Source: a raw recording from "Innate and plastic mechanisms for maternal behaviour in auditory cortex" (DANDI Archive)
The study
Pup-naive virgin female mice can learn to retrieve isolated pups after living with a mother and litter. The authors imaged calcium in excitatory or inhibitory neurons of the auditory cortex of female mice during pure tones, pup distress calls and calls morphed in tempo, to ask how much of the cortex's sensitivity to pup calls is innate and how experience and oxytocin shape it.

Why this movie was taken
It is one of many recordings, not chosen for its content. NV108 (C57BL/6) is a control virgin never co-housed with pups, imaged on three consecutive days to control for hearing calls under the microscope; this is day 3. Prototypical calls, with the most common interval between syllables, were played (71b, j6a and 61f in the file label), but sound times are not stored. One grey panel shows a calcium indicator (not named) in excitatory neurons in vivo; a cell brightens as calcium rises with firing. Frames are 0.256 s apart; the 58 s clip is an excerpt (raw frames 425-658 of 1220). A 7-frame (1.8 s) running mean and spatial smoothing blur fast changes; fine flicker is photon noise. Contrast is fixed; motion and bleaching are uncorrected. Scale and orientation are unknown.

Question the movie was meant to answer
Do excitatory neurons in a naive female's auditory cortex change in calcium while prototypical pup calls are played, and if so, which cells and when?

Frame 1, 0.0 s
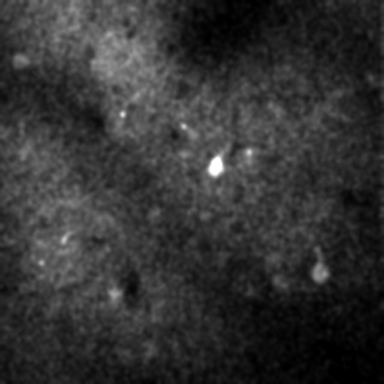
The auditory cortex of an awake or anaesthetised (not stated) naive female is seen here through its excitatory neurons. When such a neuron fires, calcium enters through voltage-gated channels and binds the indicator. Pumps and exchangers then clear it, usually over hundreds of milliseconds to seconds, so a brief burst appears as a fast rise and slower fall. Thalamic and local inputs carry the calls, while inhibition normally keeps excitatory firing sparse. The experiment asks which cells, if any, this circuit recruits to prototypical calls in a female never housed with pups.

At the start, one neuron dominates: its soma is saturated and tapers into a process, probably an apical dendrite. It may be firing, or may simply hold much indicator or chronically high calcium; a single frame cannot decide. A second, much dimmer soma far from it also sends out a process, and a few others barely rise above the background. Small bright spots are probably dendrites cut in cross-section. The diffuse haze is neuropil, the mesh of labelled dendrites and axons, and its dark gaps are probably vessels, their shadows or unlabelled cells. Most excitatory cells are therefore near resting calcium or poorly labelled.

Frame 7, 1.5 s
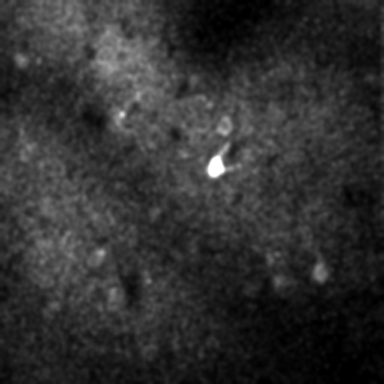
The dominant neuron very probably fires a burst by 1.5 s, and the ring-shaped neuron just beyond its apical process is starting one. Between 0.8 and 1.5 s the dominant cell's apical process nearly doubles in brightness, a second dendrite lights up from its side and the glow around its saturated soma more than doubles. Action potentials that spread back into the arbor would open calcium channels in soma and dendrites together in this way. The neighbouring soma emerges over the same second as a ring, which is indicator in the cytoplasm around an unlabelled nucleus.

Another soma, near a vessel-like gap, brightens from about 0.8 s. At the same time several small bright processes fade and the distant dim neuron begins to dim, as calcium is cleared after firing that preceded the clip. Some structures rise while others fall, yet the dark gaps and the fine neuropil texture stay the same and in place. This favours separate calcium changes in separate cells over a shift of the tissue. Nothing here can yet be tied to a call.

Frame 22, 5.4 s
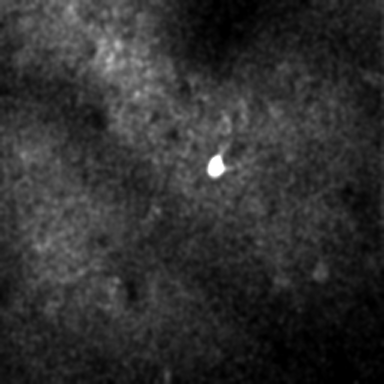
The dominant and ring-shaped neurons finish their bursts and clear calcium over these four seconds. The ring-shaped soma peaks at 2.8 s, its centre partly filled, and falls to about a third of that by 5.4 s in the same place: a rise within about a second and a slower fall, as pumps and exchangers would give. The dominant cell peaks at about 3 s. Its soma stays saturated, but the glow around it roughly halves by 5.4 s, while its apical process is already back near its starting level by 4.6 s. Thin dendrites have more membrane for their volume, and in other cortical pyramidal cells their calcium signals also decay faster than those of the soma (PMC6974354).

Other sites follow their own schedules. A bright dendritic spot peaks at 2.3 s and is gone by about 3.6 s, the soma near the vessel-like gap peaks at 1.8 s, a spot at the field's edge peaks only at about 4 s, and a faint curved outline beside the ring is brightest near 5 s. The neuropil haze and gaps hold steady, which argues against both bleaching and a change of depth.

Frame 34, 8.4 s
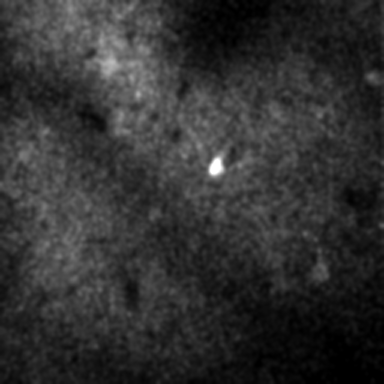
The dominant and ring-shaped neurons continue clearing calcium, and other excitatory cells become active one at a time. The ring-shaped soma sinks to a faint rim at 6.4 s and is lost in the haze by about 7 s. The dominant neuron's saturated core and the glow around it shrink steadily and its side dendrite fades, so its calcium is falling although its soma is still above the display's ceiling. The dark gap beside its apical process, perhaps a small vessel or an unlabelled cell, shows more clearly as that glow recedes.

Meanwhile an arc in the brightest neuropil, probably the cytoplasmic rim of a soma, brightens to a peak near 6.7 s, and a soma near the field's edge rises from about 7.4 s. The distant dim neuron reaches its lowest level at about 7.4 s, then recovers by 8.4 s together with its thin process, as renewed calcium entry in soma and dendrite would produce.

The neuropil texture is unchanged, so these differently timed rises and falls are probably activity rather than movement in depth. None can be assigned to a call.

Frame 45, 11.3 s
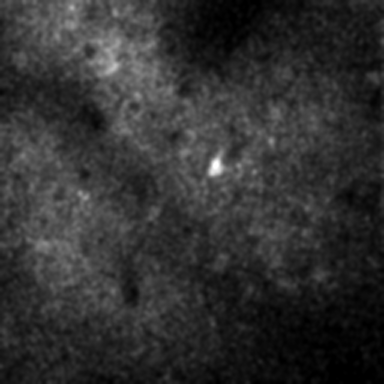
The distant dim neuron completes a small calcium transient: its soma and process brighten together to a peak at about 9.5 s and then fade towards 11.3 s, while the soma near the field's edge also declines. Activity then appears elsewhere. A pair of small bright processes peaks at about 10.5 s, and by 10.8-11.3 s a faint rim brightens around a dark centre in the brightest neuropil. This is probably the cytoplasm of a neuron around its unlabelled nucleus, since the same arc brightened a few seconds earlier. These rises overlap only partly, so the cells show no clear shared response.

The dominant neuron's saturated core keeps shrinking until little of it remains above the display's ceiling, so its signal is becoming readable. Its apical process is close to background at about 10 s but starts to return by 11.3 s while the soma is near its low point. Since dendrites gain and lose calcium faster than somata, renewed light firing probably loads the process before the soma's slower signal visibly changes.

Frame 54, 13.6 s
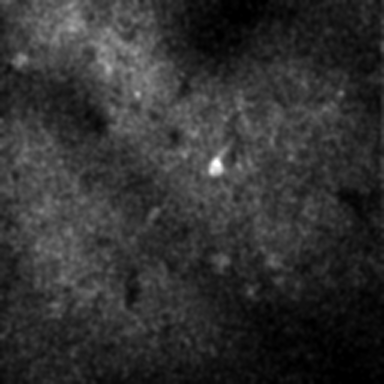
The dominant neuron probably fires a second, smaller burst on top of its long decline. Its soma stops dimming and brightens slightly by 12.8 s, its saturated core widens again, and by 13.6 s its apical process is longer and brighter than at any time since about 5 s. Soma and dendrite loading together is what back-propagating spikes would produce. The dark gap beside the process keeps its place and contrast.

Two other somata rise almost together. One lies near the edge of the field, on the other side from the edge soma seen earlier, and the second lies between the dominant neuron and the dim distant group. Both begin at about 11.4 s, peak at about 13.1 s and are still bright at 13.6 s. Shared input could recruit such a pair, though two cells starting together once could also be chance.

Elsewhere calcium is falling: the pair of bright processes is gone by 12.0 s and the arc in the brightest neuropil fades after its 11 s peak. Without sound times none of this can be linked to a call.

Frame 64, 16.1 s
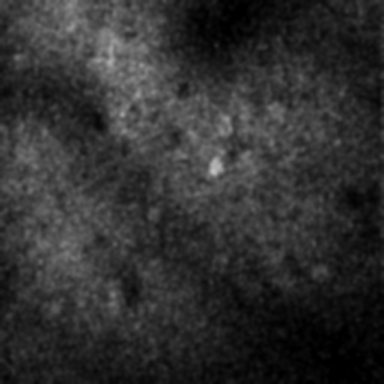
The dominant neuron clears calcium as its firing stops. Its apical process fades first, dropping after 13.8 s and reaching background by about 15.4 s, while its soma falls below saturation after 13.8 s and keeps dimming to 16.1 s. The dendrite leading the soma is the order expected when spikes cease, because thin processes shed calcium faster. The soma's profile keeps its place throughout, and the neuropil pattern does not change, so a shift in depth is not needed.

The two somata that brightened near 13 s, one near the field's edge and one beyond the dominant neuron, also decline over these seconds.

Two cells start to rise at the end. The ring-shaped neuron beyond the apical process, at background until 15.6 s, shows a faint rim at 16.1 s in the place it occupied earlier. The distant neuron reappears as a dim, roundish soma with a slightly paler centre, probably its nucleus, and as yet without its process. At such low calcium only the cytoplasmic shell of a soma stands out, so the outline need not mean a new cut through the cell.

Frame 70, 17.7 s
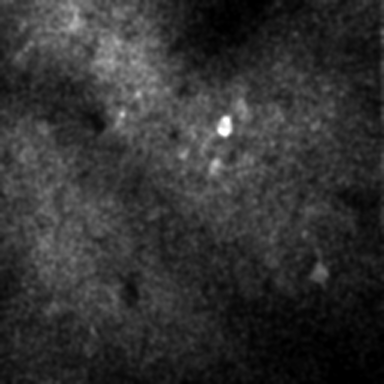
The ring-shaped neuron beyond the dominant cell fires a burst, a clear calcium transient. Its soma climbs from a faint rim at 16.1 s to near saturation at 17.2-17.7 s without changing position or outline, and its dark centre largely fills. The running mean stretches a sharp onset into such a ramp, so the faint rim at 16.1 s was its start. A faint curved process leading from the soma brightens with it and is probably its dendrite, loaded by back-propagating spikes.

This cell is not alone. The distant neuron brightens over the same interval and regains its process by 17.7 s, and a dendritic spot across the neuropil, bright in the first seconds, lights up again and peaks near 17.4 s. Just beyond the ring-shaped neuron a triangular soma begins to rise. The dominant neuron does the opposite and keeps clearing calcium, which rules out a general brightening or refocusing of the field.

A few cells of many are recruited within about a second, which fits sparse cortical activity, but whether a call drove them is unknown.

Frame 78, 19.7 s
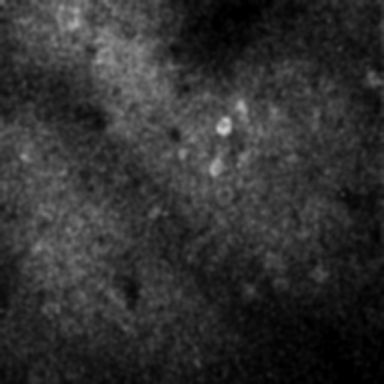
Activity passes from the ring-shaped neuron to its neighbour. The ring-shaped soma is brightest at about 17.7 s and declines to roughly 60% of that by 19.7 s, becoming a ring around a dark nucleus-like centre again. The decline is stepwise, almost levelling at 18.9-19.5 s, so the cell probably keeps firing at a lower rate while pumps and exchangers remove calcium. The centre was masked by the brightness around it, so its return does not show that calcium left the nucleus.

The triangular soma just beyond this cell has its own transient: it reaches half its rise at about 17.4 s, one second after the ring-shaped neuron, and peaks near 19.2 s. Another soma beyond the brightest neuropil brightens more weakly and peaks at 18.4 s. Because of the smoothing in time, the order of the first two is probable rather than certain, and it need not mean that one drives the other.

The distant neuron and its process fade after their own peak, and the dominant neuron has settled at a low, steady level. The neuropil stays unchanged.

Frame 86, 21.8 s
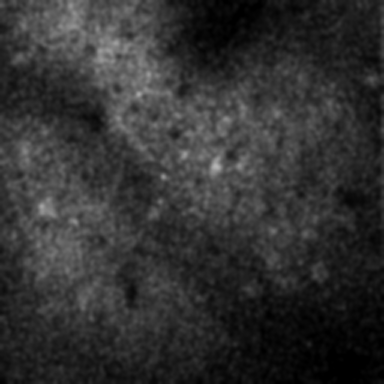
The ring-shaped neuron stops firing and clears its calcium. Its soma, nearly level until 19.5 s, falls to about half by 20.5 s and then flattens into a thin rim by 21-21.8 s. A plateau that ends in a fall and then slows towards rest is what pumps and exchangers produce once spikes cease, so the speed of the drop does not require the cell to leave the imaging plane. Its triangular neighbour, which peaked later, dims more gradually on its own schedule.

Other cells take over. From about 20.7 s a soma on the other side of the dark band brightens, and two small spots at the band's edge, probably cut dendrites, rise with each other at nearly the same time. They could be activated by the same input, or the two spots could be parts of one cell, since they rise and fall together.

The dominant neuron stays dim and tapered, without a clear transient, and the gap beside its process keeps its contrast. No call response can be assigned.

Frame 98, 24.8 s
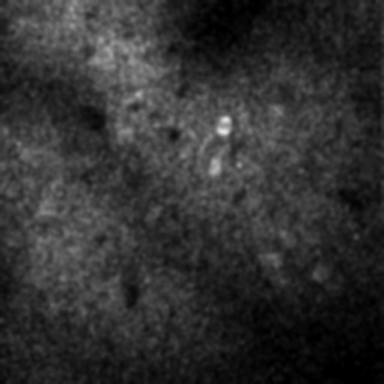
The ring-shaped neuron beyond the dominant cell fires again at 24.8 s. Its soma is only a faint rim at 24.3 s, and half a second later it is about five times brighter above its surroundings, with a dimmer centre that is probably the nucleus. A curved process beside it brightens at the same time; if this is its dendrite, back-propagating spikes would open calcium channels in both. The running mean stretches such a jump, so the true rise is probably large and sharp. The cell sits exactly where it rose and fell earlier, so this is repeated firing by the same neuron.

Before that, the distant neuron and its curved process have a smaller transient that peaks at about 23.0 s and then declines. The soma across the dark band and the two spots at the band's edge fade after peaking near 22.3 s.

The dominant soma does not rise with its neighbour, so the burst is specific to one cell. A link to a call remains untested.

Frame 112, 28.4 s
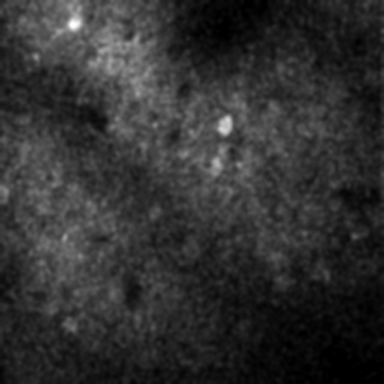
The ring-shaped neuron continues its burst and then begins clearing calcium. Its soma is near the display's ceiling by 25.3 s, its centre fills by 26.1 s, and it stays there until about 27.4 s before falling by 28.4 s. The curved process brightens to a peak at 26.1 s and meets the soma, which identifies it as this cell's dendrite, and it is gone by 27.1 s while the soma is still bright. Thin dendrites clear calcium faster, having more membrane for their volume.

Several other cells are active in the same seconds. A neuron beyond the brightest neuropil rises from about 26.1 s and peaks near 27.6 s together with an oblique process continuous with its soma, which marks a burst that invades the dendrite. An arc near the dark band peaks at 26.1 s, and small spots among the neuropil, two of them bright at the very start of the clip, light up again together near 27 s; they are probably processes of one cell.

The dominant neuron does not take part. The neuropil and gaps are unchanged, so these are calcium changes rather than a shift in depth.

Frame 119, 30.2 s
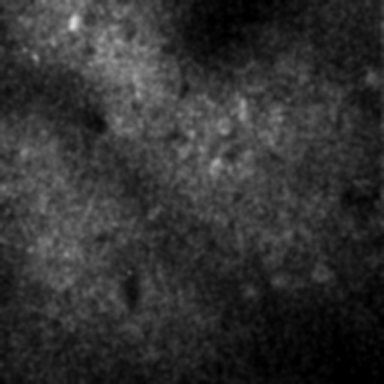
The ring-shaped neuron clears the calcium from its burst, with pumps and exchangers returning it toward rest. Its soma loses about three quarters of its excess signal between 28.4 and 30.2 s, becomes a ring around a darker centre by 29.2-29.7 s and then fades more slowly, staying in place throughout. The slowing fall has a time constant of about 1.6 s, as expected of clearance seen with a calcium indicator. The centre is the nucleus, masked by brightness at 28.4 s.

The neuron beyond the brightest neuropil also declines, its processes fading ahead of its soma, the same order as in the ring-shaped cell.

New activity starts at the end. The elongated profile beside the ring-shaped neuron, in the place of the triangular soma seen earlier, begins a second rise from about 29.7 s, a small structure near the brightest neuropil peaks at 29.4 s, and a soma near the field's edge brightens. The dominant neuron remains at its low level; its apparent changes of outline are within photon noise.

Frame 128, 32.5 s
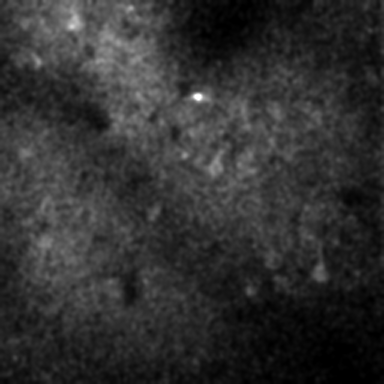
A compact structure just beyond the ring-shaped neuron, beside a dark gap, loads with calcium. It is a faint arc at 31.2 s, bright by 31.7 s and saturated by 32.3 s, with short side extensions. The rise takes about a second, the structure does not move, and the gap beside it stays put, so a calcium transient explains it better than entry into the plane. It is smaller than the nearby somata and may be a dendrite cut across or the edge of a soma lying mostly above or below the plane; an autofluorescent body would not brighten by itself.

Other cells keep their own timing. The elongated neuron beside the ring-shaped cell peaks at 31.0 s and then fades. The distant neuron brightens from about 30.5 s, shows its triangular soma and thin process, peaks near 31.5 s and is declining by 32.5 s; soma and dendrite rising together fit a burst. The ring-shaped neuron sinks into the haze as it reaches rest.

The dominant neuron stays low. Nothing links these events to a call.

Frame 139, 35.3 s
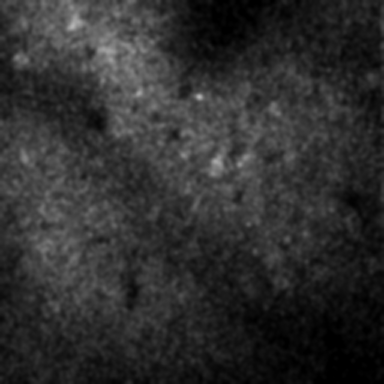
The compact structure beyond the ring-shaped neuron clears calcium. It stays saturated until about 33.0 s, loses its side extensions by 33.5 s, falls below saturation around 34.3 s and is a small, dimmer spot by 35.3 s, without moving. Its fall has a time constant of about 2 s, similar to that of the ring-shaped soma, and the thin extensions clear before the core. Rise, fall and order all fit a calcium transient.

Other cells rise meanwhile. The neuron beyond the brightest neuropil fires again, more weakly than before, starting near 32.5 s and peaking at 33.5 s. A soma near the field's edge starts at about the same time and peaks near 34 s, and a dim soma in the distant group is brightest at 33.5 s. The distant neuron and its process, in contrast, fade away by about 34.5 s. Cells therefore move in opposite directions at one moment, while the neuropil stays unchanged.

The dominant neuron shows no clear transient.

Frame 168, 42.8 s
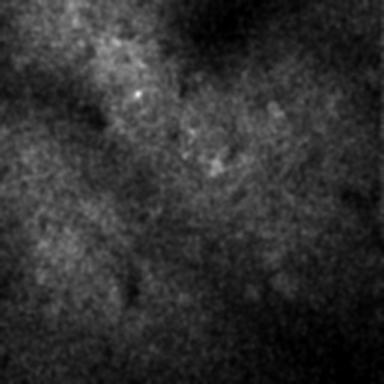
A compact structure at the edge of the brightest neuropil, beside the dark band, undergoes a clear calcium transient. A faint spot before, it rises from about 38 s, is brightest at 39.9 s with a short process pointing away from it, then shrinks and falls below saturation by 42.8 s without moving. A rise within one to two seconds and a fall over several seconds fit calcium entry followed by clearance, probably with some continued firing because the fall is slow. It is smaller than a soma here. Another recording of the same field that day shows a full-sized soma with a process pointing the same way at this spot, so it is probably the edge of a neuron lying mostly outside the plane.

The neuron beyond the brightest neuropil has a weaker transient that peaks at 38.4 s, just before, and a few small spots flash between 37 and 39 s. The earlier compact structure is back at background by about 38 s. The distant neuron stays silent, and the dim profile with a process near it is a neighbouring cell.

The dominant neuron persists without a clear transient. The link of any of this to calls is unknown.

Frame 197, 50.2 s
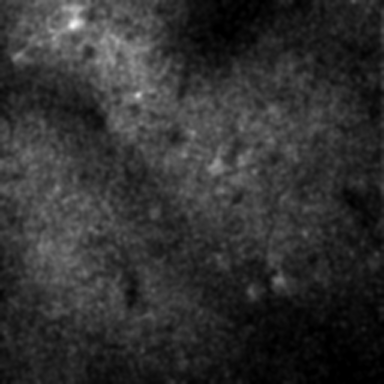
Several excitatory neurons begin to load calcium almost together at about 50 s. The neuron beyond the brightest neuropil is not evident at 48.9 s, but 1.3 s later its soma is near saturation and an oblique process running from it has lit up, as back-propagating spikes would produce. Over the same second or so the compact spot beside the dark band brightens again in place after its slow clearance, two distant somata rise (one from 48.4 s, the other just starting at 50.2 s), and a soma near the field's edge begins to brighten. The number of sites rising together is more than their separate activity would give by chance. Common input could do this, a sound or the cortex's own fluctuations.

Before that the field is quiet. The main exception is the distant neuron, which reappears from about 46 s, peaks with its process at 47.6 s and fades below its peak by 50.2 s, a small transient of its own.

The dominant neuron stays dim without a clear transient. The neuropil is unchanged, so a depth shift is unlikely. No response can be assigned to calls without sound times.

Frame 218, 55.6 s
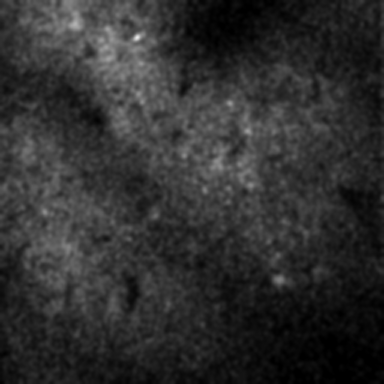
The group of neurons recruited at about 50 s reaches its peak and then clears calcium. One of the two distant somata shows the clearest course: it peaks at 51.7 s, well above anything it did before, and then declines in place with a time constant of about 4 s, slow enough to suggest some continued firing. Its neighbour rose slightly earlier and less, peaking near 50.4 s, and fades by about 53 s. The neuron beyond the brightest neuropil peaks at 51.2 s and the compact spot beside the dark band at 50.9 s; both fade over the next 2-3 s.

Small spots among the neuropil also flash together at about 52 s. Two of them were bright together at the start of the clip and again near 27 s, so they are probably processes of one cell that has fired repeatedly.

Shared input probably recruited several of these cells, but without sound times a call response cannot be claimed. The dominant neuron and the ring-shaped neuron take no part. By 54.5 s a new bright spot rises separately in the neuropil and peaks near 55.6 s, after the group has largely recovered.

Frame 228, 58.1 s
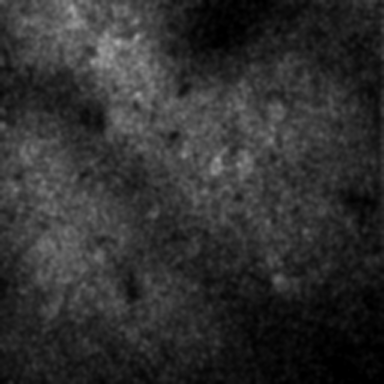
Activity falls back to scattered small events in the final seconds. The bright neuropil spot fades from its peak near 55.8 s, and two smaller spots, probably cut dendrites, peak at 55.6-56.3 s and are largely gone by 57.3 s. A soma near the vessel-like gap brightens from about 55.8 s, peaks at 57.1 s and is fading by 58.1 s. It occupies the same place as the soma that rose in the first two seconds, so this neuron has probably fired twice. The distant soma that was brightest near 51.7 s keeps clearing calcium and is now dim.

The dominant neuron still shows a dim tapered soma and a faint process, with no rise beyond its usual fluctuation since about 20 s. Its shape is that of the first seconds, at far lower calcium.

The field has kept the same depth and texture throughout, so the brightenings in the clip are mostly real calcium transients: sparse, mostly at separate times, and clearest in the ring-shaped neuron, which burst at about 3, 17 and 25-27 s. Whether calls drive them needs sound times.

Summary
Excitatory neurons let calcium in when they fire and then pump it out, so the indicator brightens quickly and fades more slowly. Auditory input excites them, while inhibition usually keeps firing sparse. Here most cells stayed near background, and a few dozen somata and processes brightened briefly, mostly at different times.

The dominant neuron fired at about 1-3 s, declined, rose slightly again at 12-13.5 s, then fell below saturation after 13.8 s to a low steady level by about 18 s. The ring-shaped neuron beyond it burst three times, peaking at 2.8, 17.5 and 25-27 s, and then stayed at rest. A triangular soma beside it peaked at 19.2 and 31.0 s, a neuron beyond the brightest neuropil most strongly at 27.6 and 51.2 s, and compact structures at 32.5 and 39.9 s. At about 50 s several cells rose nearly together.

A change of imaging depth does not explain these events. The fine neuropil pattern is as similar between moments almost a minute apart as between moments four seconds apart, the gaps keep their places, and cells rise and fall in opposite directions at once. Small rapid movements averaged out by the smoothing cannot be excluded.

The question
The movie answers this partly. Calcium does change in a sparse set of excitatory neurons of this naive female. The best evidence is the ring-shaped neuron: its soma and dendrite brighten together at 24.6-26.1 s, the dendrite clears first, and the soma follows with a time constant of about 1.6 s while its neighbour stays flat. Cells that look silent may still fire, because in other population imaging only a minority of single spikes were detected, often under 10% (PMC8060029).

Whether the calls caused any of this is not answered. Without sound times, evoked and spontaneous firing cannot be separated.

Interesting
1. The dominant neuron's dendrite is back near its starting level within 2 s of its early burst, while its soma takes several seconds longer. Its later fall, from 13.8 s, has a time constant of about 1.7 s, like the ring-shaped neuron's, so it does not seem unable to clear calcium. It may have gone on firing at a waning rate, or its first load was too large to clear quickly. In another recording of the same field that day it is dim most of the time, so its brightness is a state, not simply heavy labelling. I am fairly confident of the bursts, less of the reason for the slow phase. Cell-attached recording would decide.

2. The ring-shaped neuron bursts three times, about 15 and then 9 s apart. This could be repeated tuning to a call or spontaneous bursting. In other work, prolonged sound-evoked bursts in auditory cortex were largely absent in untrained mice (PMC7459331), but this female has heard calls on earlier days. Aligning the bursts to sound times and comparing silent trials would separate these.

3. Several cells across the field start to rise together at about 50 s, more than chance would give if each acted alone. A call reaching several tuned cells, or a spontaneous population event, could do this. One such event is thin evidence; the full recording with sound times would show whether it recurs with the calls.

